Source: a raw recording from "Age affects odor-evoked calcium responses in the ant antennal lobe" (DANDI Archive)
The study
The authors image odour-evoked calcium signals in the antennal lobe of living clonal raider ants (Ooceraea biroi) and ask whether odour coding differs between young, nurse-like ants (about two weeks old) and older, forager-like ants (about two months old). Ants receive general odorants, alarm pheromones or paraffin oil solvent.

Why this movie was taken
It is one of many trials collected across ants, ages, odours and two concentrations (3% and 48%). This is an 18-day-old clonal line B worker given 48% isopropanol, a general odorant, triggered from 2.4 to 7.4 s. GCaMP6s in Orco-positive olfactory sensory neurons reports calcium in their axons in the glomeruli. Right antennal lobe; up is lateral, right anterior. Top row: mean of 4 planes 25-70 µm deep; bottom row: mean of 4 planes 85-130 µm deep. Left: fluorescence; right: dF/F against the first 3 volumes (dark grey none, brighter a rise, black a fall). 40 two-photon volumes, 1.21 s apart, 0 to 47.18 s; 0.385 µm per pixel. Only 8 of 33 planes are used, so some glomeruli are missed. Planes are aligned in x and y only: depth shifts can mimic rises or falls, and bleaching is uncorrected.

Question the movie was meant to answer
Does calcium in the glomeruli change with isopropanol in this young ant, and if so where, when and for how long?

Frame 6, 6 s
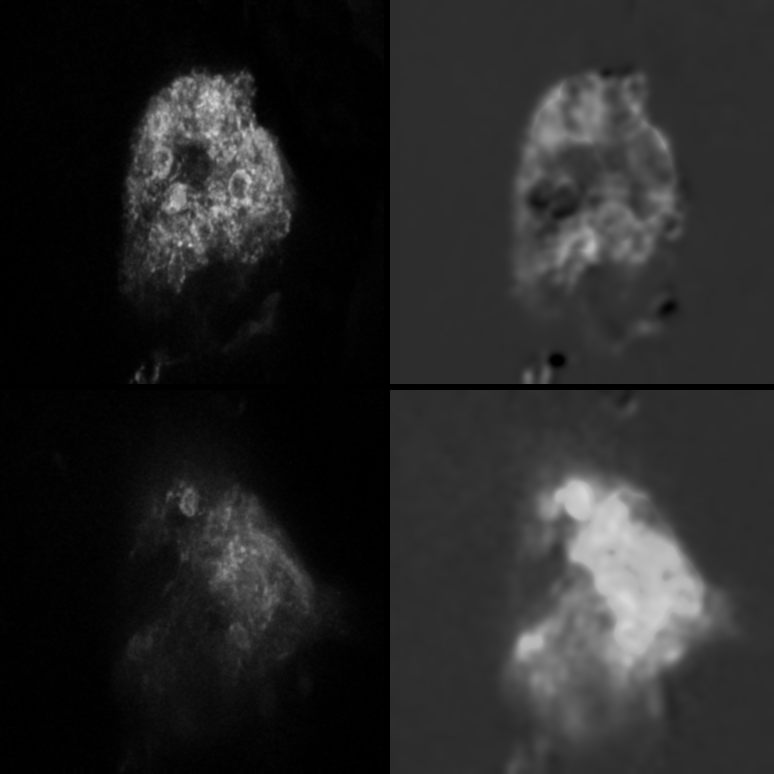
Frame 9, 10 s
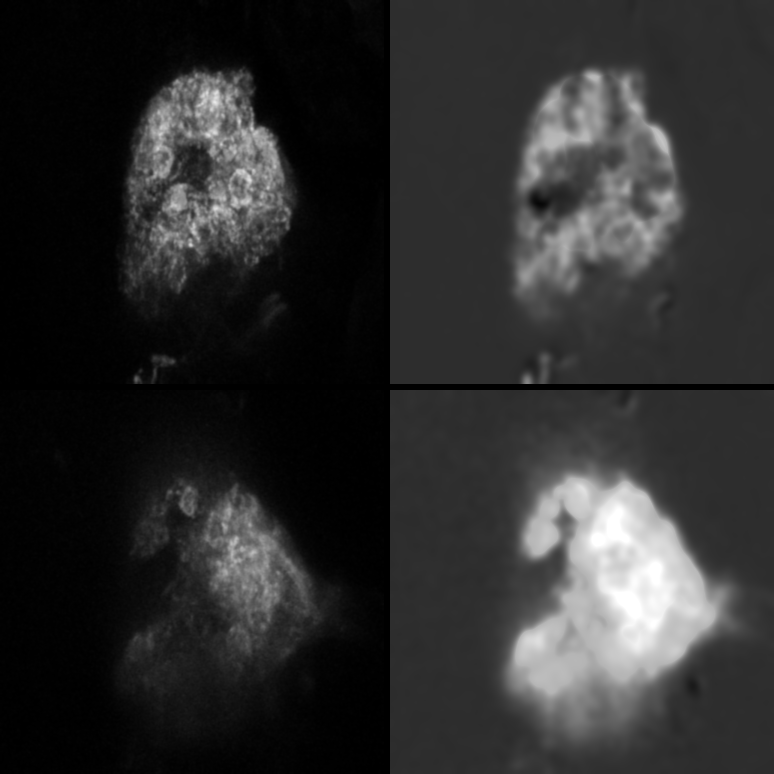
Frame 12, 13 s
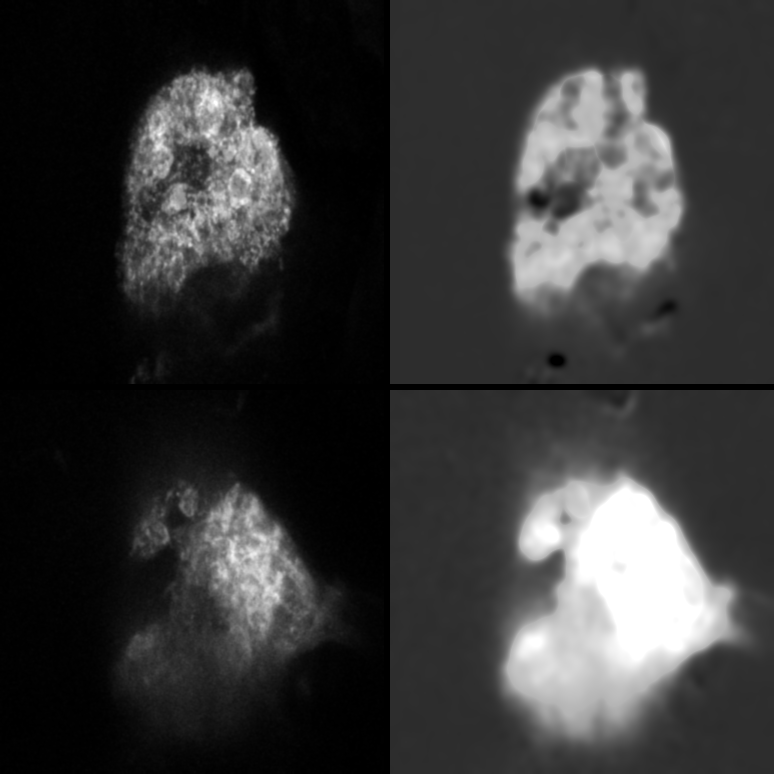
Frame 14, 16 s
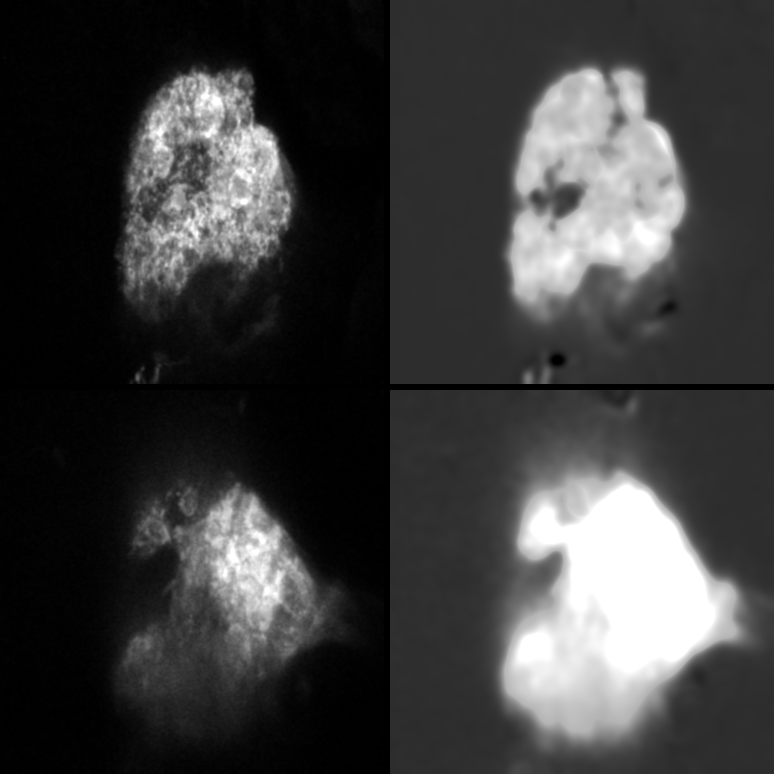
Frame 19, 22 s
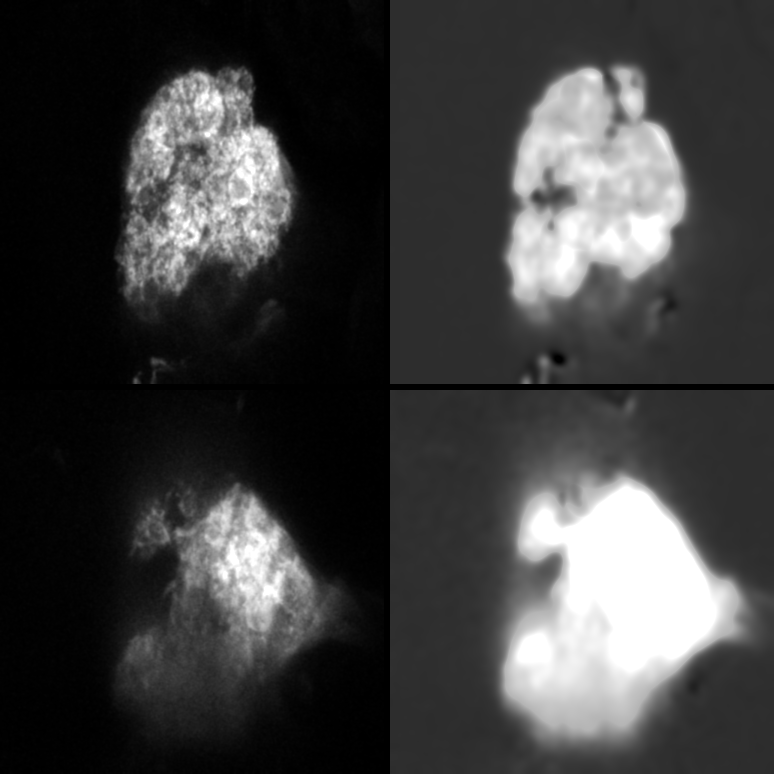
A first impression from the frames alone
The earliest and most selective responder goes from excitation to a deepening sub-baseline state while the rest of the deep lobe is still elevated. Seen: this glomerulus is the only clear rise at 3.6 s. It levels off near 130% above baseline, fades from about 18 s, crosses baseline around 30 s and keeps darkening to 47 s. The glomerulus just posterior to it and the main deep lobe stay well above rest. According to the notes, another isopropanol trial on this ant repeats the early rise and later fall with the ring still in view. Inference: neurons with the most sensitive receptor for this odour may enter a long silent period after strong drive, through depolarisation block, adaptation of spontaneous firing, or presynaptic inhibition lowering terminal calcium. If so, one odour channel would change sign over tens of seconds, and the response window chosen for analysis would decide whether it counts as excited or inhibited. Slippage out of the planes remains a serious rival here, because the ring fades, depth drift is visible elsewhere, and a dark haze later extends beyond the lobe beside it.

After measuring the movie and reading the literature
Early odour responder dims; movement not excluded
In one ant, the first spot in the smell centre to light up to isopropanol later looked darker than at the start in both trials, but the brain shifts under the microscope, so it is not shown that the nerve cells fell silent.

The deciding tests could not be run: following the glomerulus through all 33 planes, solvent trials, a calcium-insensitive signal, and the same glomerulus in other ants. Everything below comes from one ant.

A compact ring-shaped glomerulus at the lateral edge of the deep lobe leads the isopropanol response in 2 of 2 trials: 89% against 38% for the main deep lobe at 4.8 s in the main movie, 75% against 21% in the replicate. Exact latency is soft, because the ring was already 13% up at 2.4 s in the main movie.

It later falls below its starting level in 2 of 2 trials. In the main movie this happens at about 35 s, ending 30-50% down while the posterior glomerulus and deep lobe remain high. That fall cannot be read as calcium: the ring pattern dissolves (match 0.97 to 0.57), distant landmarks degrade, and a neck of axons comes into view. Averaging four planes 15 µm apart, with 25 of 33 planes left out, could produce it, since the ring spans only about 16 µm (inference from its box size). Strong activation also lowers pattern match, and the ring was not found in the upper panel, so displacement in depth is inferred, not seen.

The replicate is better registered, and its evidence is mixed. The ring reaches baseline at 19 s and ends 42% down, against 17% for the upper lobe. Relative to that lobe it is 30% low; none of 142 discs on bright patches in three other movies is that low, though three come within 5 points. This goes against simple bleaching. But barely responding puncta next to it fall further (63%), the pre-odour signal was already falling, its late level equals the resting level in the main movie, and single motion jumps leave the ring 58-85% down. The posterior glomerulus recovers at the same frame, so early recovery is not special to the ring; in the main movie that glomerulus stays high.

Two other isopropanol ants showed no matching glomerulus, but it was not identified in them. The source passages describe broad isopropanol responses and a tiny negative deflection to propionic acid, not this switch; figures were unavailable. Nearest opened work, PMC5960692, shows odour-specific time courses in fly sensory axons, mostly returning to baseline within 20 s.

Verdict: the early response is real; the deepening darkness in this movie is probably displacement plus bleaching (about 60%). A genuine undershoot stays possible at about 30%. Depolarisation block, adaptation and presynaptic inhibition are all untested.

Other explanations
1. Early recovery without suppression (about 65% as a component). In other6 the ring is at baseline by 19 s while three distant deep regions are still raised, but the posterior glomerulus recovers at the same frame and the haze earlier. So it is a regional difference, in 1 well-registered trial. In the main movie the posterior glomerulus does not recover by the end, which goes against a stable regional pattern.

2. Unsteady baseline and bleaching. Ring box falls 583 to 461 raw units over the three pre-odour volumes of other6 and rises 308 to 393 in main; other6's late level (303-336) equals main's resting level. Against: even versus the lowest pre-odour volume the fall is -0.31. Laser power and volume position were re-adjusted between trials, so absolute comparison is weak.

3. Local tilt at the lateral edge in other6. Adjacent puncta (-0.63) and haze (-0.32) fall too. Against: the puncta may be axons of the same neurons.

4. True long suppression of resting calcium (adaptation, presynaptic GABA or depolarisation block), about 30%. Supported by the 142-disc comparison; not separated from rivals 2 and 3, and the three mechanisms are untested.

5. Display artefact. Rejected: present in linearised fluorescence.

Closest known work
Nearest opened: PMC5960692 (passages). Drosophila sensory-axon calcium has odour-specific on, off and prolonged courses after 10 s odour; most positive responses return to baseline within 20 s and some odours give negative responses during the stimulus. Same: decay differs between odours and glomeruli in sensory axons. Left as new, if real: in an ant, excitation followed by at least 20 s below resting level in one glomerulus.

PMC11265976 (passages opened): same data set; no such phase described in the parts read.
PMC4994068 (passages opened): fly presynaptic post-odour hyperpolarisation shaped by GABA receptors; voltage, over about 1-2 s.
PMC3226658 (passages opened): 5 s odour gives long adaptation of fly axon calcium; smaller repeat responses, not lowered rest.
PMC6038709 (passages opened): CALX shapes calcium recovery and resting level; possible mechanism only.
PMC4735300 (passages opened): prolonged firing after some odours; opposite direction.
PMC5676773 (not opened, abstract opening seen in search): odours inhibit basal firing of fly olfactory neurons; primary inhibition.

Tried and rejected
- Tests the claim needs that could not be run: depth registration in all 33 planes, solvent and 3% trials, a calcium-insensitive channel, the homologous glomerulus in other ants.
- Ring template in the upper panel late on: 0.31, no better than chance.
- In-plane tracking gives the same curve as the fixed box, so x-y drift is not the cause; haze subtraction makes the late fall larger.
- Matching late main frames to the 4-methyl-3-heptanol view for direction of shift: 0.26-0.27, too low to use.
- Control discs in three other movies: came out against a purely generic dimming.
- Claim that early recovery is unique to the ring: dropped, because the posterior glomerulus recovers at the same frame in other6.

